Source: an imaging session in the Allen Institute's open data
# Two bands of visual cortex, 60 µm apart, see the same picture differently

When a photograph flashed in front of this mouse, the population of neurons 177 µm below the surface of its visual cortex fired in two bursts, one as the picture appeared and one as it vanished. Neurons just 60 µm deeper did nearly the opposite. Their activity swelled while the picture stayed on and collapsed when it went off. That deeper response also depended on what the animal was doing. When the mouse paused in her running it all but disappeared, while the two bursts above it carried on.

This is one session in one mouse. Numbers are measurements from that session, results from other work are attributed, and the mechanisms are interpretations that the recording did not test.

## The circuit and the experiment

Primary visual cortex receives signals from the eye by way of the thalamus. In the textbook scheme they arrive mainly in layer 4, pass up to layers 2 and 3, and go down to layer 5. Layer 1, at the surface, holds only scattered inhibitory cells.

Two-photon imaging followed 3,638 cell bodies in eight stacked planes, each 400 µm across, at depths from 42 to 280 µm. The mouse, a female of five and a half months, carried the calcium indicator jGCaMP8s in excitatory and inhibitory neurons alike, in a form that stays in the cell body. "Activity" below means firing inferred from calcium, sampled every 93 ms. Light from the screen, faintly visible in the recording, confirmed the stimulus timing to about 20 ms.

The layers can only be inferred. Cell bodies were sparse at 42 µm, smallest and most numerous at 209 µm, and larger and fewer at 280 µm. My guess is that the planes from 177 to 237 µm lie in or beside layer 4 and that the deepest reaches layer 5. That is much shallower than usual (O'Herron and colleagues, 2020, place layer 4 near 350 µm), and the planes labelled 165 and 177 µm may really be about 30 µm apart, so the order of the planes is more trustworthy than their absolute depth.

The mouse was at the training stage in which natural photographs replace gratings. One of eight pictures flashed for 250 ms, repeatedly, with 500 ms of grey between flashes. Licking when the picture changed earned water. The hour held 283 changes, with five minutes of grey screen on either side and a short film at the end. Leaving aside 19 changes that came with free water, the mouse caught 60% in the first 25 minutes, starting to lick at only about 10% of repeats, then gave up and caught 4 of 151 in the last half hour. She ran for 86% of the task.

Half of the cells were reliably excited by at least one repeated picture: 14% at 42 µm, 28% at 86 µm and 53–60% from 165 µm down. Together the cells identified the picture on 99.9% of held-out flashes.

## Response timing is arranged in thin bands

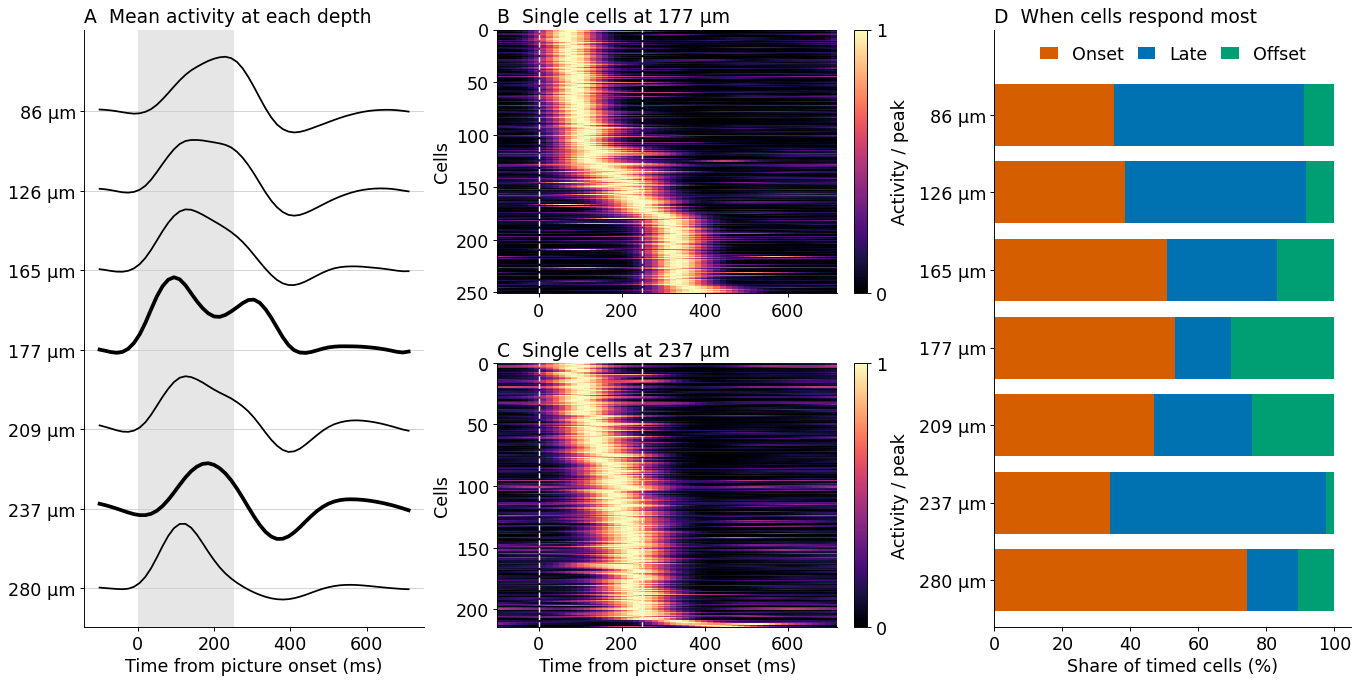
*Grey shading and dashed lines mark the picture. Curves in A are scaled to equal height. B and C show each cell's response to its best picture, with the cells ordered using separate trials.*

**1. One band marks the edges of a flash and another its middle.** In 1,338 cells the strongest response was reliable enough to time. Onset cells peaked about 100 ms after the picture appeared and late cells at about 200 ms. Offset cells peaked at about 320 ms, some 70 ms after the picture had gone.

At 177 µm, 53% of the timed cells were onset cells, 30% offset cells and only 17% late cells. At 237 µm, 2% were offset cells and 64% late cells, although onset and late timing graded into each other there. Just as the upper band gave its offset burst, the lower band fell to 59% of its pre-flash activity. The plane between them was a mixture. Depth did not simply make responses slower: at 280 µm, 74% were onset cells, while at 86 and 126 µm late cells were again the majority.

Offset responses were the most sharply confined. Counting all cells, they occurred in 2% at 126 µm, 7% at 165 µm, 18% at 177 µm, 12% at 209 µm and 1% at 237 µm, returning to about 5% at 280 µm. The contrast between the two bands held in all four quarters of the field, and it survived full subtraction of the glow from surrounding tissue. It was not a blanket effect of picture content, since the late rise and the following dip at 237 µm came with all eight pictures.

The mouse thalamus contains both transient and sustained cells (Aydın and colleagues, 2018). A plausible explanation is that these inputs are weighted differently at different depths. The dip, deepest at 237 µm but present in most planes, could reflect inhibition recruited by the offset burst, although no connection was measured.

**2. Offset responses have their own preferences, and fast and late cells keep different company.** An offset response was not an echo of the onset response. Of 108 cells that gave both, only 3 preferred the same picture at onset and offset, where chance would give about 16. This is expected of a cell that sums light and dark across its receptive field. Removing a picture reverses the change in light that showing it produced, so the picture that best excites the cell on arrival should be poor at exciting it on departure.

The division by timing persisted with nothing to look at. At 209 µm, where offset and late cells are intermingled, each kind fluctuated with its own band during the long grey periods. Of the offset cells there, 78% followed the offset cells above more closely than the late cells below. Of the late cells, 72% did the reverse. The correlations were small, about 0.017 within a kind and 0.006 between kinds. But the difference exceeded all 5,000 shuffles, allowed for running speed, and was present before the task began.

Offset cells were not a group apart, however. They followed the onset cells above almost as closely (0.015), and 72% of the onset cells at 209 µm also sided with the upper band. The line runs between fast cells, whether onset or offset, and late cells. The two kinds may draw on different inputs or be wired preferentially among themselves.

## Running switches on the slow response

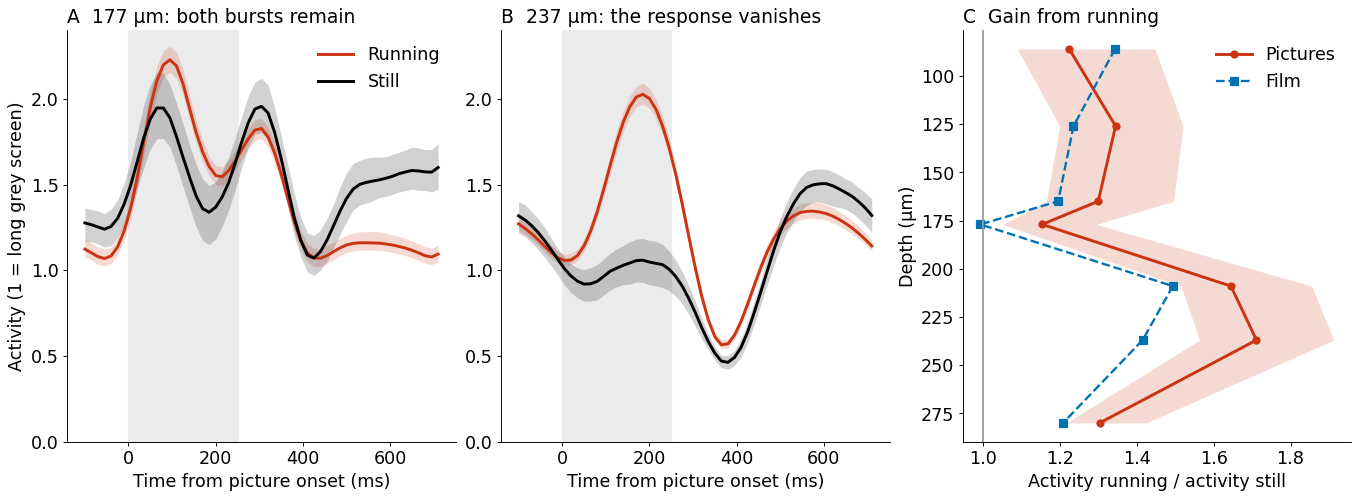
*Flashes without licking from the last 32 minutes of the task, with the eight pictures weighted equally. Coloured and grey bands around the curves are 95% intervals. C compares total activity, background included.*

**3. The late response collapses when the mouse pauses.** Later in the session the mouse paused often, giving 245 flashes at rest interleaved with 1,439 during running. At 237 µm, activity late in the flash stood 58% above its pre-flash level during running and 17% below it at rest. The late cells of that plane kept only 6% of their response to their preferred picture. The band was not blind at rest, as its cells still identified the picture on 65% of flashes, against 96% during running.

The effect resembled a switch. Walking at 2–15 cm/s gave as much activity during the picture as running above 45 cm/s, and the response was already gone within about two seconds of a stop. Most pauses lasted little longer than that, and activity partly recovered in the handful that passed four seconds, so prolonged rest may be different. Over the whole picture period, running multiplied activity by 1.71 at 237 µm (95% interval 1.55–1.93), by 1.64 at 209 µm and by only 1.15 at 177 µm (1.04–1.30). The film gave an independent test and the same pattern: 1.41, 1.49 and 0.99. On a blank screen, running left the 237 µm band unchanged (0.98), so it acted on the visual response.

The loss was not peculiar to the lower band. Late cells lost most of their response at every depth from 86 µm down, and the average response to repeats also nearly vanished at 86 and 126 µm, where such cells are common. Nor were the fast cells immune. Across all depths, onset cells kept 48% of their preferred response at rest and offset cells 71%, against 17% for late cells. The nearly unchanged average at 177 µm therefore hides losses in individual cells.

Closed eyes cannot explain the result, because the upper band still answered the flashes. Brain movement is unlikely too. The mouse tended to brake slightly at each flash, but the late response was at least as large when she did not. Wheel speed was not the whole story, however. While she drank, still moving at about 10 cm/s, activity at 209 and 237 µm was 32% and 24% lower than during ordinary running, whereas the other planes from 86 µm down changed by about 10% or less. Arousal, pupil size or gaze could be the real cause, and none was measured here.

Horrocks and colleagues (2024) found with electrodes that locomotion shifts visual cortical neurons from transient to sustained firing. This session suggests that the shift falls most heavily on late cells, wherever they lie. One possible mechanism is that active states relieve the inhibition that otherwise cuts a response short. A simple inheritance from the thalamus fits less well, since Aydın and colleagues found that running most strongly boosted a transient class of thalamic cell.

## The upper layers emphasise change, and responses fade over the hour

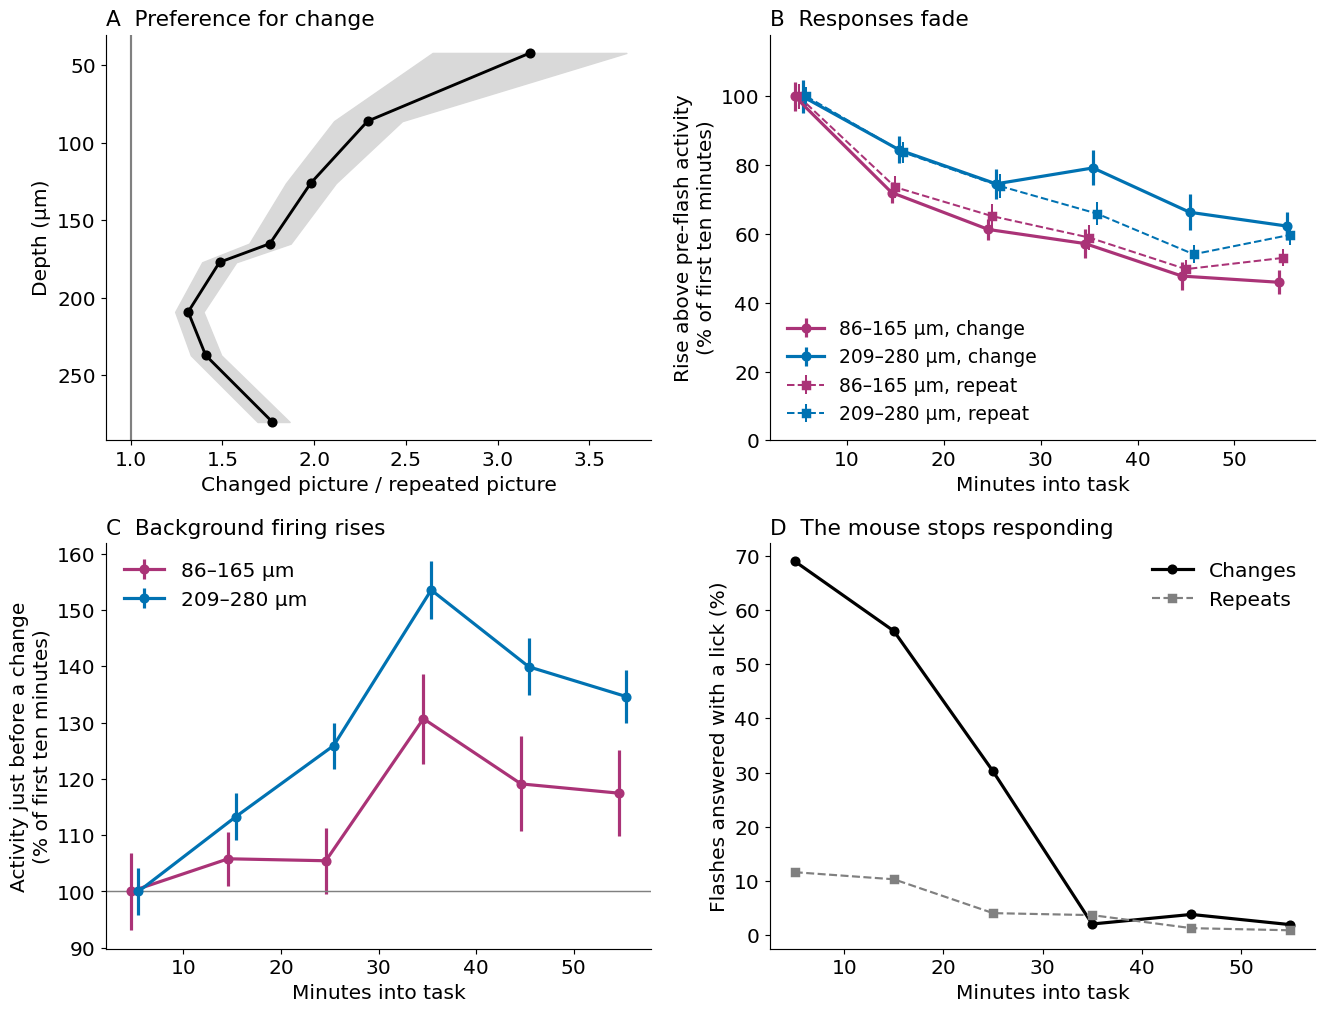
*A compares the first flash of a picture with the last repeat of the same picture; the band is a 95% interval. B and C use only trials on which the mouse was running; bars are standard errors.*

**4. Preference for a changed picture is weakest in the middle and grows towards the surface.** A picture evoked more activity when it had just replaced another than when it had been repeating. The ratio was lowest, 1.3, at 209 µm. It rose to 1.5 at 177 µm, 2.0 at 126 µm, 2.3 at 86 µm and 3.2 among the sparse cells at 42 µm. It also rose downwards, to 1.8 at 280 µm. Overall, 26% of cells reliably preferred the first flash and under 2% the last.

Higher background firing in the middle planes could dilute their ratio, but the gradient remained with background removed (5.1 at 86 µm against about 2.3 at 177–209 µm). One repetition did most of the work: by the second flash, activity was within about 20% of its final level. A slower memory lay underneath. Each doubling of the time since a picture was last shown, over a range of roughly 13 to 220 seconds, added about 7% to its change response in the upper planes and 5% in the deep ones.

Synapses that weaken with use can account for behaviour and neural adaptation in this task (Hu and colleagues, 2021). The profile here fits that idea. Adaptation is least in the presumed input layer and would accumulate with each further synapse, upwards or downwards.

**5. Responses fade within the hour while background firing rises.** Between the first ten minutes and the last twenty, the rise in activity evoked by a change fell by 53% at 86–165 µm (95% interval 46–58%) and by 35% at 209–280 µm (27–43%). Only the 280 µm plane largely held its response. The loss was not special to changes, since responses to repeats fell by 49% in the upper planes and 44% in the deep ones.

Meanwhile, firing just before a change grew by 20% in the upper planes and 38% in the deep ones, which were also a third more active on the grey screen after the task than before it. At depth the two trends nearly cancelled, so that total activity during a change fell by only 9%, against 41% above. The comparisons within the task use running trials only. Fading of the indicator is a poor explanation, since brightness fell by just 4–10%. The focus moved by less than 1 µm.

It is tempting to read the decline as the reason the mouse quit, but the evidence is weak. The steepest fall came in the first twenty minutes, while she was still working, and there was no further step as her hit rate dropped from 30% to 2%. While she worked, caught changes evoked only 7% more upper-layer activity than missed ones, with an uncertainty of 15 percentage points either way. After she quit, ignored changes still drove 2.2 times the repeat activity at 86 µm, and the population told changes from repeats on 86% of flashes, down from 98%.

The cortex thus kept reporting changes that the animal no longer acted on. My guess is that the decline is habituation to pictures that each flashed hundreds of times. Slowly waning arousal or motivation, which might also explain the rising background, remains a rival that one session cannot exclude.

## Suppressed cells, drifting preferences and indifferent neighbours

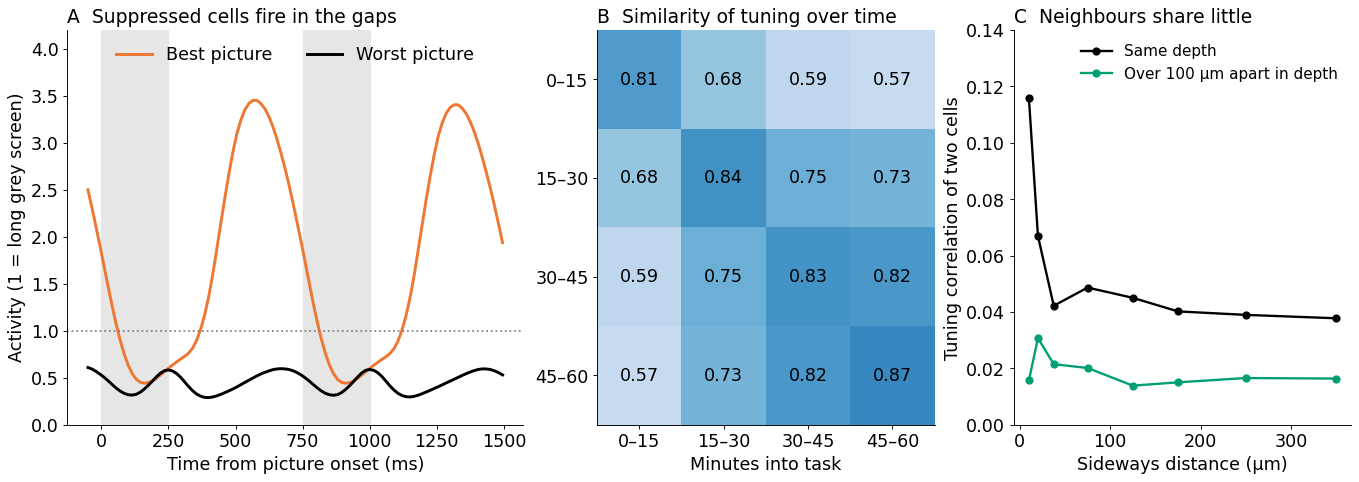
*In A, the pictures followed by the most and least gap activity were chosen for each cell on separate trials. B shows the median correlation between a cell's responses to the eight pictures in two periods.*

**6. Suppressed cells carry the picture through the gap.** Pictures reliably suppressed 284 cells, or 7.8%. They made up 6% of cells at 86–165 µm and 10% at 209–280 µm. On a blank screen they were about four times as active as other cells. Pictures halved that activity.

Their firing in the gap was more than a return to baseline. After its best picture, a suppressed cell rose to three times its blank-screen activity, peaking a little over 300 ms after the picture had vanished. After its worst picture it stayed at half. The suppression during the two pictures was similar, so the gap firing does not simply mirror how hard the cell had been pushed down. Nor is it lingering calcium, because it rises from a trough.

From these cells alone, the picture could be identified in 80% of gaps, against a chance level of 12.5%. An equal number of other cells managed 66%, so the trace is stronger in suppressed cells but not confined to them. In the gap just before a change, the suppressed cells named the previous picture 75% of the time and the coming one 8%. The trace was nearly full-sized after a single flash.

Inhibitory VIP cells are suppressed by familiar pictures in this task (Garrett and colleagues, 2020), and some of these cells may be of that type, but the label cannot tell. A slow, pattern-specific after-response, something like an afterimage, would explain the selectivity. The trace could in principle help bridge the gap. Against that, it was no more accurate before caught changes than before missed ones (75% and 77%).

**7. Favourite pictures drift, but the population's message holds.** Within any quarter of an hour, the picture preferences of responsive cells were repeatable, with correlations of 0.81–0.87. Between the first and last quarters the correlation fell to 0.57. Most of the shift came early, when responses were also fading fastest, and the last two quarters agreed at 0.82.

Between the two half hours, 64% of responsive cells kept their favourite picture, compared with 78% when the two sets of trials were interleaved in time. The 237 µm band was least stable (48% against 68%), and also the most broadly tuned. Timing was only modestly steadier: 85% of timed cells remained onset, late or offset cells, but chance alone would give 39% for timing and about 14% for pictures. The population's message survived: a readout fitted to the first quarter identified 97% of pictures in the last.

Changes in behavioural state can masquerade as drift in the code (Sadeh and Clopath, 2022). These preferences were all measured during running, but a change in arousal or gaze as the mouse lost interest could still explain them. They need not imply rewiring.

**8. Sideways distance says little about what a cell prefers.** Two responsive cells in the same plane had a tuning correlation of 0.12 when they were within 15 µm, 0.07 at 15–25 µm, and 0.04–0.05 at all greater distances. The excess among touching cells may be shared light. Cells 15–50 µm apart had the same favourite picture 15% of the time, and cells more than 200 µm apart 14%. Cells stacked above one another, more than 100 µm apart in depth, correlated at about 0.03 or less, so there was no sign of strong columns for these pictures. Duplicates do not distort this picture, as only four vertically aligned pairs had closely matching activity.

Neighbouring cells presumably draw different samples from a common pool of inputs, which scatters picture preference across the tissue. What was orderly in this piece of cortex was how cells responded, and that followed depth. A few tens of micrometres changed when cells fired, how strongly they favoured a changed picture, and how much of their response survived when the mouse paused.

